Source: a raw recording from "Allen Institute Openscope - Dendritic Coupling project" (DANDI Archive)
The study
The authors film awake, head-fixed mice, free to run on a wheel, with a dual-beam two-photon mesoscope, recording two depths of a visual cortical area at once. They ask whether coupling between apical dendrites and cell bodies depends on how well visual input matches predictions.

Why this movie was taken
It is one of many recordings, not chosen for what it shows, from a session with pattern-violating reversed playback. Female mouse 662470 (Rbp4-Cre;Camk2a-tTA;Ai93, 95 days old), posteromedial visual area; layer 5 pyramidal neurons express GCaMP6f (brighter when calcium rises). Left panel: nominal depth 18 µm, aimed at apical dendrites. Right: 349 µm, aimed at cell bodies. A bright cell can ghost at the same spot in the other panel. Movies shown: 'worms' reversed 0.7-9.7 s, 'Touch of Evil' forward 10.7-19.7 s, 'worms' reversed then forward 20.7-29.7 s, 'Touch of Evil' reversed then forward 30.7-39.7 s, 'worms' forward 40.7-49.7 s; blank screen between. Mean running speed is 0 except about 2 cm/s at 35-42.5 s. Excerpt of 50.18 s, 160 frames, about 0.31 s apart, each averaging 3 raw frames (9.5 Hz); motion-corrected, denoised, shrunk; fixed contrast per panel, gamma 0.7. Scale not recorded.

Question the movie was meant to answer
Does calcium signal change in either plane during the movies, blanks or running, where and when, and do the two planes change together?

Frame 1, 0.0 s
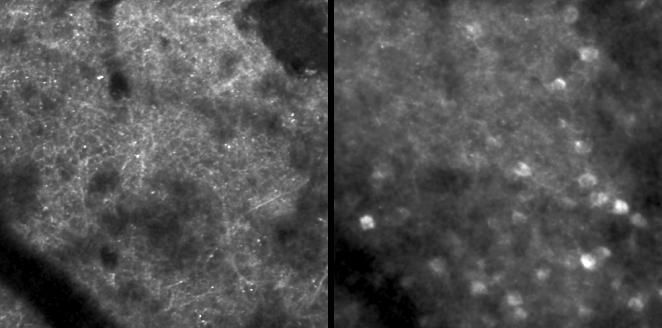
Layer 5 pyramidal neurons span the cortical depth: their cell bodies sit deep, and each sends an apical dendrite toward the surface, where it branches into a tuft. In other work, feedback axons contact the tuft while feedforward input arrives largely on basal and perisomatic dendrites. Spikes can travel back up the apical trunk, and strong tuft input can trigger dendritic calcium spikes, so the two compartments may act together or separately. GCaMP6f reports the resulting calcium, rising quickly and fading over several hundred milliseconds. Reversed movies will test whether unexpected visual sequences change that coupling.

At this moment the mouse is still and the screen is blank. The shallow plane holds a dense mesh of fine processes and bright puncta, probably tuft branches and spines or branches cut in cross-section, interrupted by unlabelled gaps, the largest probably surface blood vessels. In the deep plane, perhaps two dozen cell bodies stand out from hazy neuropil. Several are rings, because GCaMP fills the cytoplasm and is largely kept out of the nucleus, as expected in healthy neurons. A few somata are much brighter, but one frame cannot separate recent firing from high expression, nor show which tuft branch belongs to which soma.

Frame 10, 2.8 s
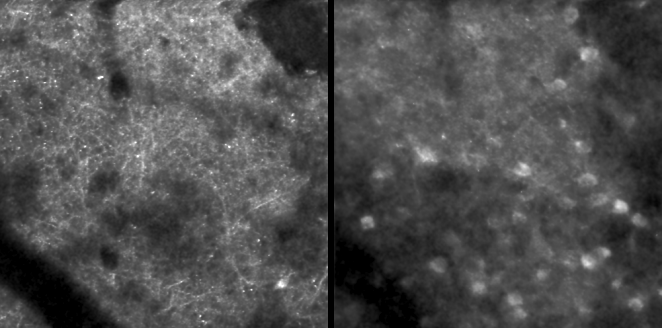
With the reversed "worms" movie on since 0.7 s and the mouse still, layer 5 neurons and dendrites produce a brief cluster of signals in both planes about a second after onset, then return to separate events. In the deep plane, one small soma rises at 1.6 s, peaks at 1.9 s and is almost back to baseline by 2.5 s, as expected after a short spike burst; the soma beside the upper vessel-like gap peaks at 1.6 s. Another, fuzzier cell lights up only at 2.8 s. Several somata that were bright at the start dim, some before movie onset, so part of their initial brightness was recent firing, and the stimulus need not have ended it.

In the shallow plane, a short branched process flashes at 1.6-1.9 s, in step with the small soma, while puncta scattered through the mesh brighten modestly and settle by 2.2 s. Nothing darkens or shifts, so shared activity is likelier than movement. A compact dendritic segment lights from 1.6 s, is brightest at 2.5 s and is still bright at 2.8 s, perhaps from a backpropagating burst or dendritic spike. A faint spot at the same position in the deep plane is probably its ghost, so it is not evidence of coupling.

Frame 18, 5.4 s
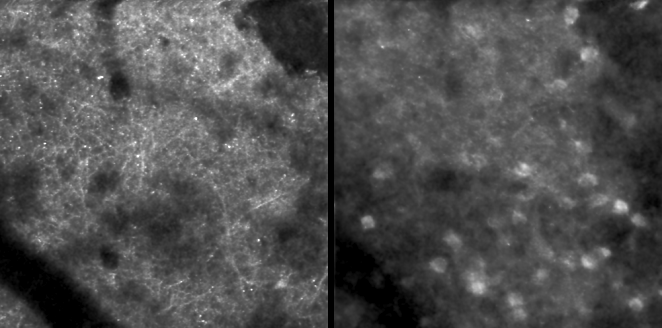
Layer 5 activity passes from one neuron to another as the reversed "worms" movie continues, each cell on its own timetable. In the deep plane, the fuzzy cell that lit at 2.8 s is dimmer at 3.2 s and nearly at baseline by 3.8 s, consistent with GCaMP6f decay after a short burst. A ring-shaped soma then brightens modestly around 3.8-4.1 s and subsides. By 5.0 s two nearby somata rise together, one with a hazy surround that is probably its own out-of-focus processes and cytoplasm, and at 5.4 s two cells near the far edge join them. These onsets may follow different movie features, or be spontaneous; one presentation cannot decide.

The tuft mesh shows no matching widespread rise, so these somatic events had no visible shared dendritic signal, although the active cells' tufts may lie outside the field. The compact dendritic segment, still bright at 2.8 s, has faded by 3.8 s, so its event lasted about two seconds.

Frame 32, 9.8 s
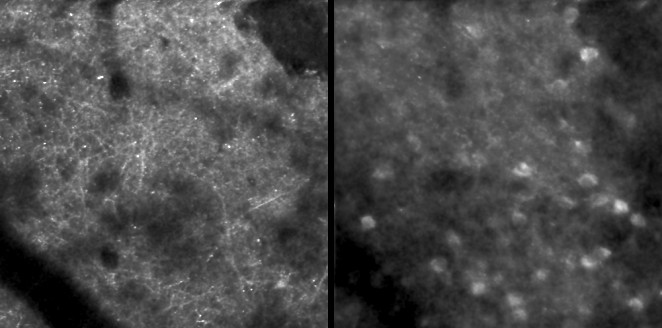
Layer 5 firing stays sparse and staggered through the end of the reversed "worms" movie. In the deep plane, the soma with the hazy surround has already lost much of its calcium by 6.0 s. The surround fades with it, supporting the idea that it was part of the same neuron's signal. The two far-edge cells also subside. A compact soma near the lower vessel-like gap then peaks around 7.6 s, a soma below the central gap at 7.9 s and a third, well separated, at 8.2 s; each decays within about a second, consistent with brief spike bursts. At 8.5 s several somata brighten weakly together, among them the one beside the upper vessel-like gap, which stays raised until 9.5 s and is falling by 9.8 s. They may share a visual drive, but one coincidence could be chance.

None of the strong flares has an obvious partner in the tuft mesh. Two neighbouring puncta near the upper gap flash at 9.5 s, while that soma is raised but some way off, and another group at the edge is bright at 9.5-9.8 s. They are probably short pieces of dendrites cut by this thin plane. All began before the screen went blank at 9.7 s, so none is an off-response.

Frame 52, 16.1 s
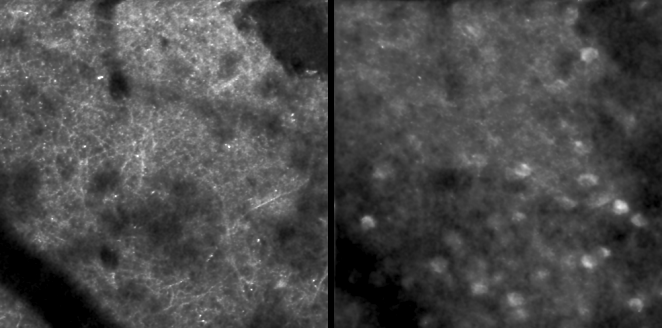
Layer 5 neurons do not respond as a population when the forward "Touch of Evil" movie starts at 10.7 s: the somata look much the same at 12.0 and 12.9 s. About two and a half seconds in, three well-separated neurons fire in quick succession. The large soma beside the upper vessel-like gap saturates at 13.3 s and stays there until 14.2 s; one in the lower part of the deep plane begins at 13.6 s and peaks at 13.9 s; a smaller soma with a bright spot inside it jumps at 13.9 s. All were low at 12.9 s and are near baseline by 15.1 s, as expected for spike bursts, the first one longer. Shared drive from a movie feature is plausible, but one presentation cannot exclude chance.

The tuft mesh shows no widespread rise during these bursts. A straight process brightens alone at 15.1-15.5 s and is back at its resting level by 15.8 s, while the mesh around it stays in focus, so dendritic calcium is likely; it follows the somatic bursts too late to be their direct partner. The compact segment active during the previous clip flashes again at 10.1 s, in the blank, and the edge puncta that lit at 9.8 s have faded by 10.7 s.

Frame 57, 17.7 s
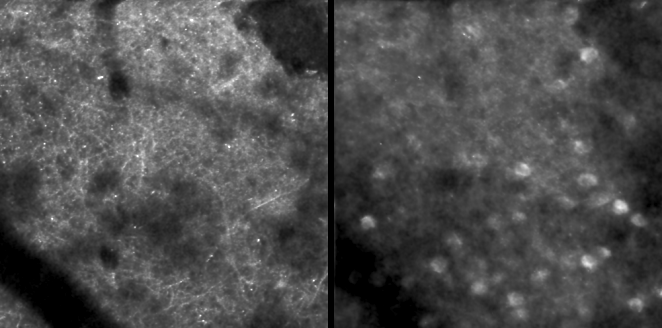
Layer 5 firing stays sparse late in the forward "Touch of Evil" movie, with the mouse still: two small events stand out against a steady population. At 16.7 s a faint soma left of centre in the active cluster brightens, holds through 17.0 s and is fading by 17.4 s. At the same moment, hazy tissue beside the bright pair of somata flares and extends along a faint oblique band. It has largely subsided by 17.4 s, while the pair itself barely changes. This is probably an out-of-focus neuron and its processes, or local neuropil, firing briefly. The shared onset may reflect common input, but could be chance. A small structure at the far edge is brighter at 17.7 s, too late to follow its decay.

The tuft mesh shows no matching rise, so these events have no visible dendritic partner here. The straight process noted earlier remains visible with little change, so much of its brightness is probably resting fluorescence.

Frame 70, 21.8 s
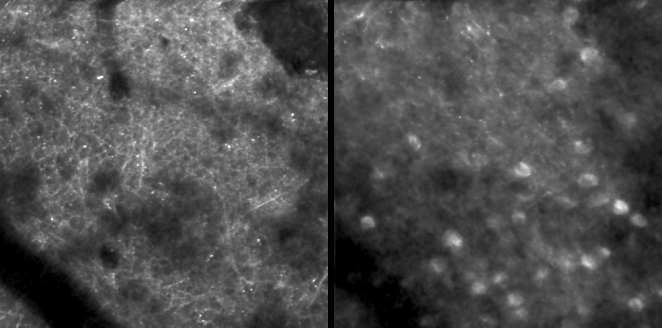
Layer 5 neurons keep firing sparsely late in the clip, fall quiet across the movie offset at 19.7 s and the blank, and become active again early in the next clip. In the deep plane, a fuzzy soma beside the ring-shaped one above the central gap rises at 18.9 s, peaks at 19.3 s and is nearly back by 19.6 s. The soma beside the upper vessel-like gap also peaks at 19.3 s and is near baseline by 19.9 s. Both rises precede offset, so neither is an off-response.

Nothing obvious follows the new movie by 21.1 s, but at 21.8 s, about 1.1 s in, two separated and previously faint somata are bright together. A small triangular cell body and the fine processes around it also brighten in the upper deep plane. Their sudden rise fits calcium in one or more neurons and their neurites better than a focus shift, because the neighbouring tissue keeps its texture. A shared visual drive is plausible, though unproven.

In the tuft mesh, a few neighbouring puncta along one course flash at 18.9 s and are gone by 19.6 s. They are the puncta that flashed at 9.5 s, so one dendrite was probably active twice, and this event overlaps the fuzzy soma without showing that they belong together. At 21.8 s the mesh shows no matching widespread rise.

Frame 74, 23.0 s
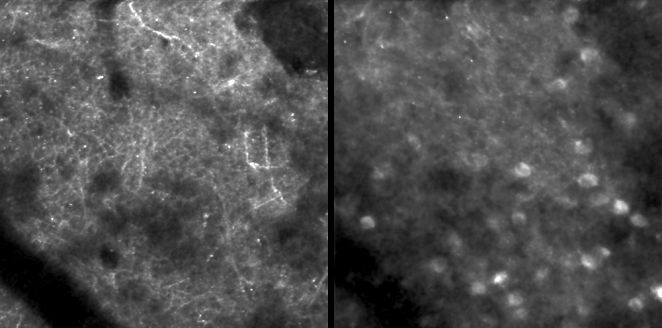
Layer 5 dendrites now produce the strongest tuft signals so far, about 2 s into the third clip. At 22.4 s a process beside the large vessel-like gap flashes, with a fainter one elsewhere, and both are mostly gone by 22.7 s. By then a set of thin, connected branches has begun to rise, as have a crossing branch nearby and a long process elsewhere in the mesh; all are brighter by 23.0 s. Calcium fills whole branches rather than single puncta, which suggests bursts propagating back into the tufts or dendritic calcium spikes, although slow imaging cannot tell where they began.

In the deep plane, the two somata lit at 21.8 s fade quickly, while the small triangular body and its processes are brightest at 22.1 s and fade over the next second. An edge soma flares briefly at 22.4 s, in the same frame as the first tuft process. A small soma and another at the far edge then rise at 22.7 s and strengthen at 23.0 s, and the far-edge one follows the connected branches closely. These are the clearest matches between planes yet, but shared input could align unrelated cells, and no trunk links these branches to those somata.

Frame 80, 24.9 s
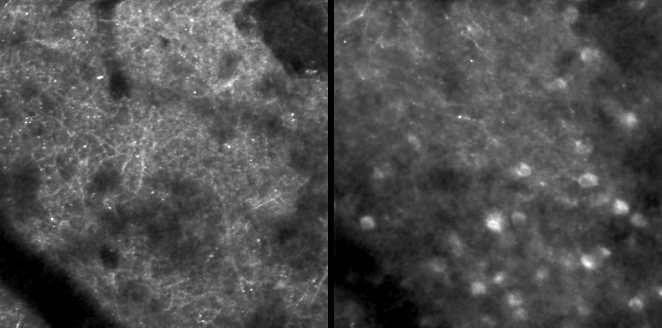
Layer 5 neurons pass activity on to a different set of cells and branches, with the tuft active in a second, separate wave. The branches that lit up by 23.0 s are back near baseline at 23.4 s, while the small soma and the far-edge soma that rose with them fade over the next frame or two. Thin dendrites probably clear calcium faster because of their high surface-to-volume ratio.

At 23.7 s other dendrites light up: a near-straight process in the central mesh, branches beside a small vessel-like gap and a compact segment nearby. A short process near the large gap follows at 24.0 s, and all have faded by 24.3 s. One soma of a touching pair rises at 23.7 s and peaks at 24.0 s, so the planes overlap again, though shared input could align unrelated cells.

Coincidence is not the rule: a fuzzy soma flares at 24.9 s while the tuft mesh is quiet, perhaps because its tuft lies outside the field or was not recruited.

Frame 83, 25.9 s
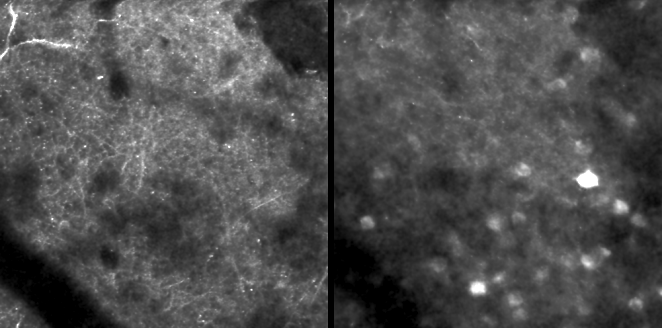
Layer 5 neurons produce the strongest somatic bursts and the thickest dendritic event so far, now that the third clip is near its midpoint, where playback probably turns from reversed to forward. The fuzzy soma that flared at 24.9 s peaks at 25.2 s and then decays. A short tuft segment and several pieces in line with it flash in the same frame and are mostly gone by 25.9 s, so here the somatic rise is seen first, though nothing shows they are one cell. At 25.6 s a thick forked branch at the edge of the mesh lights along its whole visible length, and it is brighter still at 25.9 s. Such continuous filling of a thick branch fits a dendritic calcium spike or a backpropagating burst better than isolated synaptic input.

In the deep plane, one ring-shaped soma is only modestly raised at 25.6 s, then saturates the display at 25.9 s, hiding its nucleus; a second, distant soma jumps with it, suggesting strong bursts. Because the forked branch was already bright while these somata were not, and lies far laterally from both, it probably belongs to another neuron. Shared drive from the playback switch is plausible but unproven.

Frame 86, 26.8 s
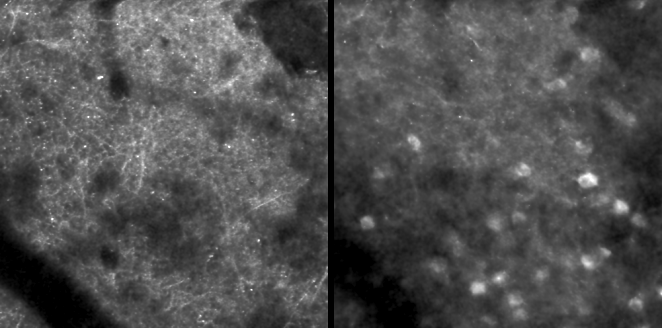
Layer 5 neurons clear the calcium from the strong mid-clip events, then activity moves to other cells. The thick forked branch has dimmed by 26.2 s and is almost back in the surrounding mesh by 26.5 s, so its event was a single brief one. The ring-shaped soma recovers more slowly: its nucleus reappears as a darker centre at 26.5 s, yet its cytoplasm remains raised at 26.8 s. That difference fits faster clearance from thin dendrites, but the soma also peaked later and probably fired a larger burst; display saturation hides its true peak. The distant soma that jumped with it fades over the same interval.

At 26.8 s an isolated, ring-shaped soma flares and a small soma beside the fading distant cell brightens, suggesting fresh spike bursts. The tuft mesh shows no widespread counterpart; only a thin branch at its lower edge is just beginning to brighten. The staggered onsets argue against one population-wide response to the probable playback switch.

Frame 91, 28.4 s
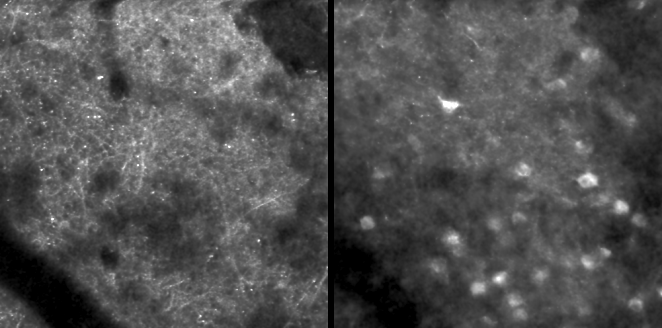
Layer 5 neurons keep handing activity from cell to cell as the third clip continues, probably now playing forward. The isolated ring-shaped soma loses most of its calcium by 27.5 s, confirming a short burst. The small soma that began to brighten at 26.8 s climbs to a strong signal at 27.5 s, peaks at 27.8 s and is falling by 28.1 s, perhaps because it fired over a longer period; it is the one that burst at 23.0 s. A soma near the lower edge joins it only briefly. At 28.1 s a previously inconspicuous neuron appears with a tapering process, and by 28.4 s its triangular body saturates: a strong burst in a cell with low resting fluorescence. The fuzzy soma below the central gap flares separately at 28.4 s.

In the tuft plane, a branch at the lower edge of the mesh lights along its length at 27.1-27.5 s, with a second, fainter process some distance along the same edge, and both fade by 27.8 s. They lie at the opposite corner of the field from the forked branch seen earlier, so this is a different dendrite, and its neuron was recruited separately about two seconds later. The triangular neuron's burst has no visible tuft counterpart.

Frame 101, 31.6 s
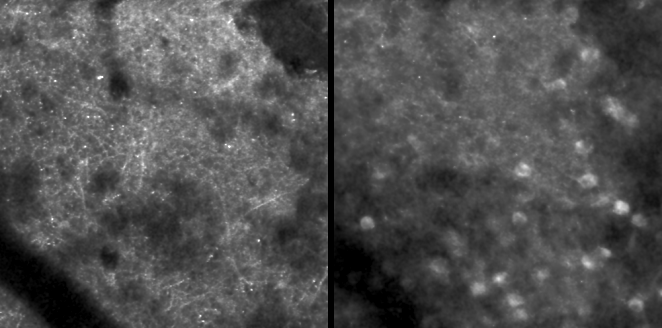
Layer 5 neurons quieten as the third clip ends, but one keeps firing across the offset into the blank. The triangular neuron loses most of its calcium between 28.4 and 29.0 s while neighbouring cells stay in focus, so its burst was brief and clearance fast. The fuzzy soma fades by 29.4 s, and a bright ring-shaped soma dims more gradually.

At 30.0 s, about 0.3 s after movie offset, the small soma of a close pair saturates while its partner barely changes. This is the cell that burst at 27.5-27.8 s: it had stayed raised since then, rose a little at 29.0 s and was already climbing at 29.7 s, so repeated bursting is likelier than an off-response. It loses its calcium slowly and is still clearly raised at 30.6 s. A faint soma elsewhere rises at 30.6 s, about when the next clip starts at 30.7 s and too early to be driven by it. From 31.2 s hazy, elongated tissue at the far edge is brighter, probably one or two out-of-focus neurons, possibly driven by the new movie.

The tuft mesh shows only small events: a short process at its edge at 29.0-29.4 s, a few puncta at 30.0 s, and at 31.6 s a short process that also flashed at 22.4 s. None clearly matches the saturated soma, so its strong output has no visible tuft partner here.

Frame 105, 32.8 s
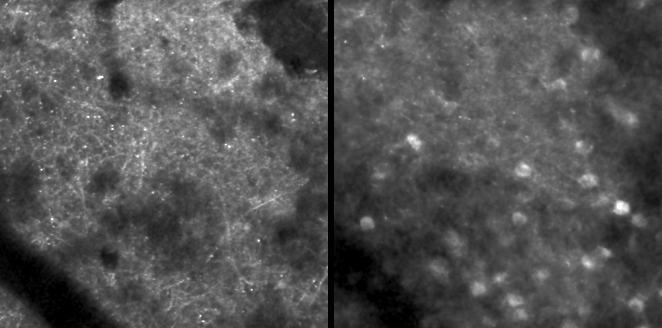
Layer 5 neurons are mostly quiet early in the reversed "Touch of Evil" clip, until a single cell bursts about two seconds in, while the mouse is still at rest. The hazy far-edge tissue has lost much of its calcium by 31.9-32.2 s, so that activity was brief; by 32.8 s only one end is brighter again, which supports two neurons lying close together rather than one. The small soma that saturated at 30.0 s also settles further.

At 32.8 s a soma above and to one side of the central gap, only faintly visible at 32.5 s, jumps within one frame, as expected for a rapid spike burst. By position and shape it is the isolated ring-shaped cell that flared at 26.8 s, and it also brightened at 21.8 and 30.6 s. It has therefore fired during "worms", in or at the edge of the blank and during "Touch of Evil", which argues against a preference for one scene. The brightest soma in the cluster also rises slightly. In the tuft mesh, the short process lit at 31.6 s has faded, and no branch visibly joins the burst.

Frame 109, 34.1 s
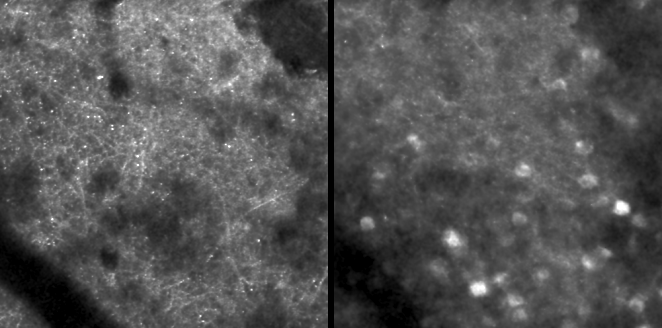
Layer 5 neurons become more active about two to three and a half seconds into the reversed "Touch of Evil" clip, but they fire in sequence rather than together, with the mouse still at rest. The slight rise in the brightest soma at 32.8 s was the start of a strong burst: the cell saturates the display by 33.1 s, stays there at 33.5 s and is only partly recovered at 34.1 s. The soma that fired at 32.8 s peaks at 33.1 s, has lost most of its calcium by 33.8 s and rises slightly again at 34.1 s, probably with a few more spikes. The brightest cell probably fired longer or repeatedly, though a heavier calcium load would also slow its recovery.

A faint soma below the central gap begins to rise at 33.5 s and is strong from 33.8 s, and a compact soma further from the gap jumps at 34.1 s. Different movie features may recruit each cell, but spontaneous firing remains possible. The tuft mesh shows no clear branch-wide rise, so these bursts have no visible dendritic partner, and all precede running.

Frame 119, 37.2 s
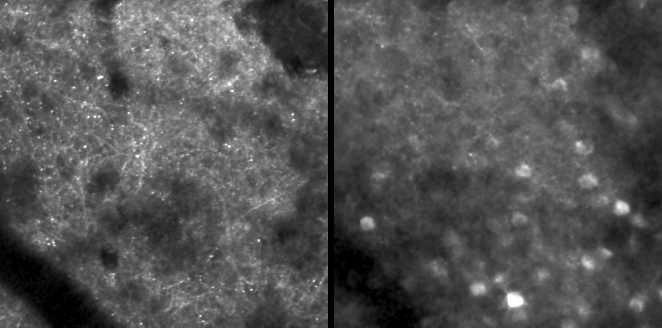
Layer 5 neurons show no clear population-wide calcium change as the mouse begins to run at about 35 s, nor at the clip's midpoint, where playback probably turns forward. Activity still passes between individual cells. The soma below the central gap loses most of its calcium by 34.7 s, while the compact soma further from it peaks at 34.4 s and declines over the next second or so. A triangular neuron, by position the one that burst at 28.4 s, is already rising at 34.7 s. It saturates at 35.0 s and has lost most of its signal by 35.7 s: another brief, strong burst, and one that began before running or the midpoint could have caused it.

A soma in the lower cluster climbs slowly from about 35.7 s, after running starts, then saturates at 37.2 s, which suggests low-rate firing followed by a burst; running, the movie or spontaneous firing could each explain it. A thin process in the deep plane looks gradually sharper, probably through a slow focus drift that was under way well before the mouse ran. The tuft mesh shows no branch-wide event, so neither burst has a visible dendritic partner.

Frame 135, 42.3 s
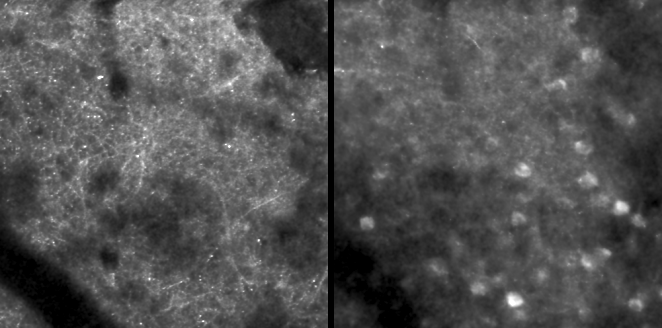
Layer 5 neurons still show no population-wide response while the mouse runs, but one cell stays active far longer than most earlier bursts. The lower-cluster soma that saturated at 37.2 s peaks at 37.6 s, has partly recovered by 38.5 s, then steps up again at 38.8 s and declines slowly, with part of it still saturated at 42.3 s. The second step shows that it fired at least two bursts, and the slow decline probably includes further spikes. Running, the movie or intrinsic drive could sustain it.

Other events are brief: the far-edge pair brightens at 38.8 s and peaks at 39.1 s, and a faint soma above and left of the central gap, the cell that fired at 32.8 s, starts to rise at 39.4 s and peaks near 39.8 s. It began before offset (39.7 s), so this is not an off-response. A deep-plane punctum, probably an apical trunk in cross-section, brightens at 39.8-40.1 s and again at 41.0 s, just after forward "worms" begins, together with a spot at the field border. A process at the edge of the deep plane lights at 42.0-42.3 s.

By 42.3 s several thin tuft branches look sharper while many puncta dim. The change is gradual and began well before running, so slow focus drift is likelier than shared dendritic calcium or locomotion.

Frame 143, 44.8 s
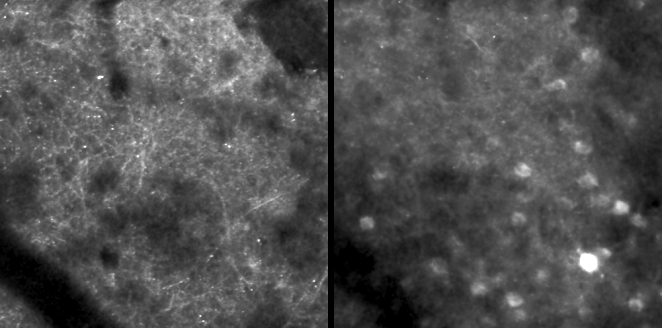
Layer 5 neurons settle as the mouse stops running at about 42.5 s, then one fires a powerful burst about four seconds into forward "worms". The larger soma of a touching pair in the lower cluster is steady until 43.9 s, slightly raised at 44.5 s, and saturates the display at 44.8 s, hiding its nucleus. Short stubs beside it also light up, probably its proximal dendrites, while its partner barely changes. Because the burst comes some two seconds after running ended, a movie feature or spontaneous firing is likelier than locomotion.

Elsewhere, a small far-edge structure flashes at 42.6 s and is gone by 43.6 s, and a bright soma near the lower edge gradually loses calcium, consistent with tapering firing.

The tuft mesh shows no branch-wide event with the burst; a faint spot at the soma's own position there is probably its ghost. The sharpened branches change only slowly through the stop, as they did before it, which fits slow focus drift better than dendritic calcium or an effect of running.

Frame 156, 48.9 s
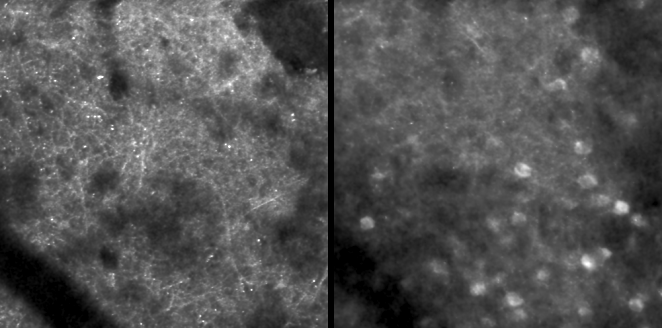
A layer 5 neuron recruits its tuft strongly for a moment near the end of forward "worms", while the soma that burst at 44.8 s slowly recovers. A branch at the lower edge of the tuft mesh begins to rise at 46.4 s, lights along its visible length at 46.7 s, and is back in the background by 47.7 s. By position it is the lower-edge branch active at 27.1-27.5 s, and the same second process lights with it, so both probably belong to one neuron recruited twice. It is not the forked branch of 25.6 s. Filling of the whole branch again fits a backpropagating burst or dendritic calcium spike. A spot at the nearby border of the deep plane brightens at the same time, probably a soma cut by the field edge; the tuft plane is dark at that spot, so it is not a ghost, but it stayed quiet at 27.1-27.5 s, so a link is doubtful. A hazy neuron elsewhere also flares at 46.7 s.

The bursting soma remains saturated at 45.4 s, its proximal stubs fade by 46.1 s, and it is still raised at 48.9 s, so further spikes probably followed the main burst. At 48.9 s the fuzzy soma that burst at 24.9 s brightens modestly. With the mouse at rest, neither plane shows a population-wide rise.

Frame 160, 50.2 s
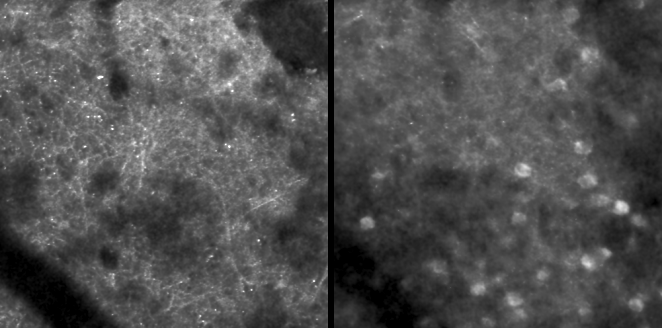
Layer 5 neurons stay quiet as forward "worms" ends at 49.7 s, with no population-wide off-response in either plane during the half second of blank that follows. The soma raised at 48.9 s has mostly faded by 49.2 s and is back in the neuropil by 49.5 s, so it probably fired only a short burst. The soma that burst at 44.8 s keeps losing calcium and now sits closer to its neighbours. In the upper corner of the deep plane, away from the soma cluster, a short thin process, faint at 48.3-48.9 s, is clearer at 49.5-49.9 s. It lies where the small triangular body and its processes lit at 22.1 s, but this change is slight and gradual, so slow focus drift could explain it as well as weak calcium; either way it precedes offset.

The tuft mesh holds steady. Across the excerpt, somatic bursts were mostly sparse and staggered and rarely had a visible tuft partner; the clearest overlap between planes came at 22-26 s. Without traced trunks or repeats, neither coupling nor a reversal effect can be established.

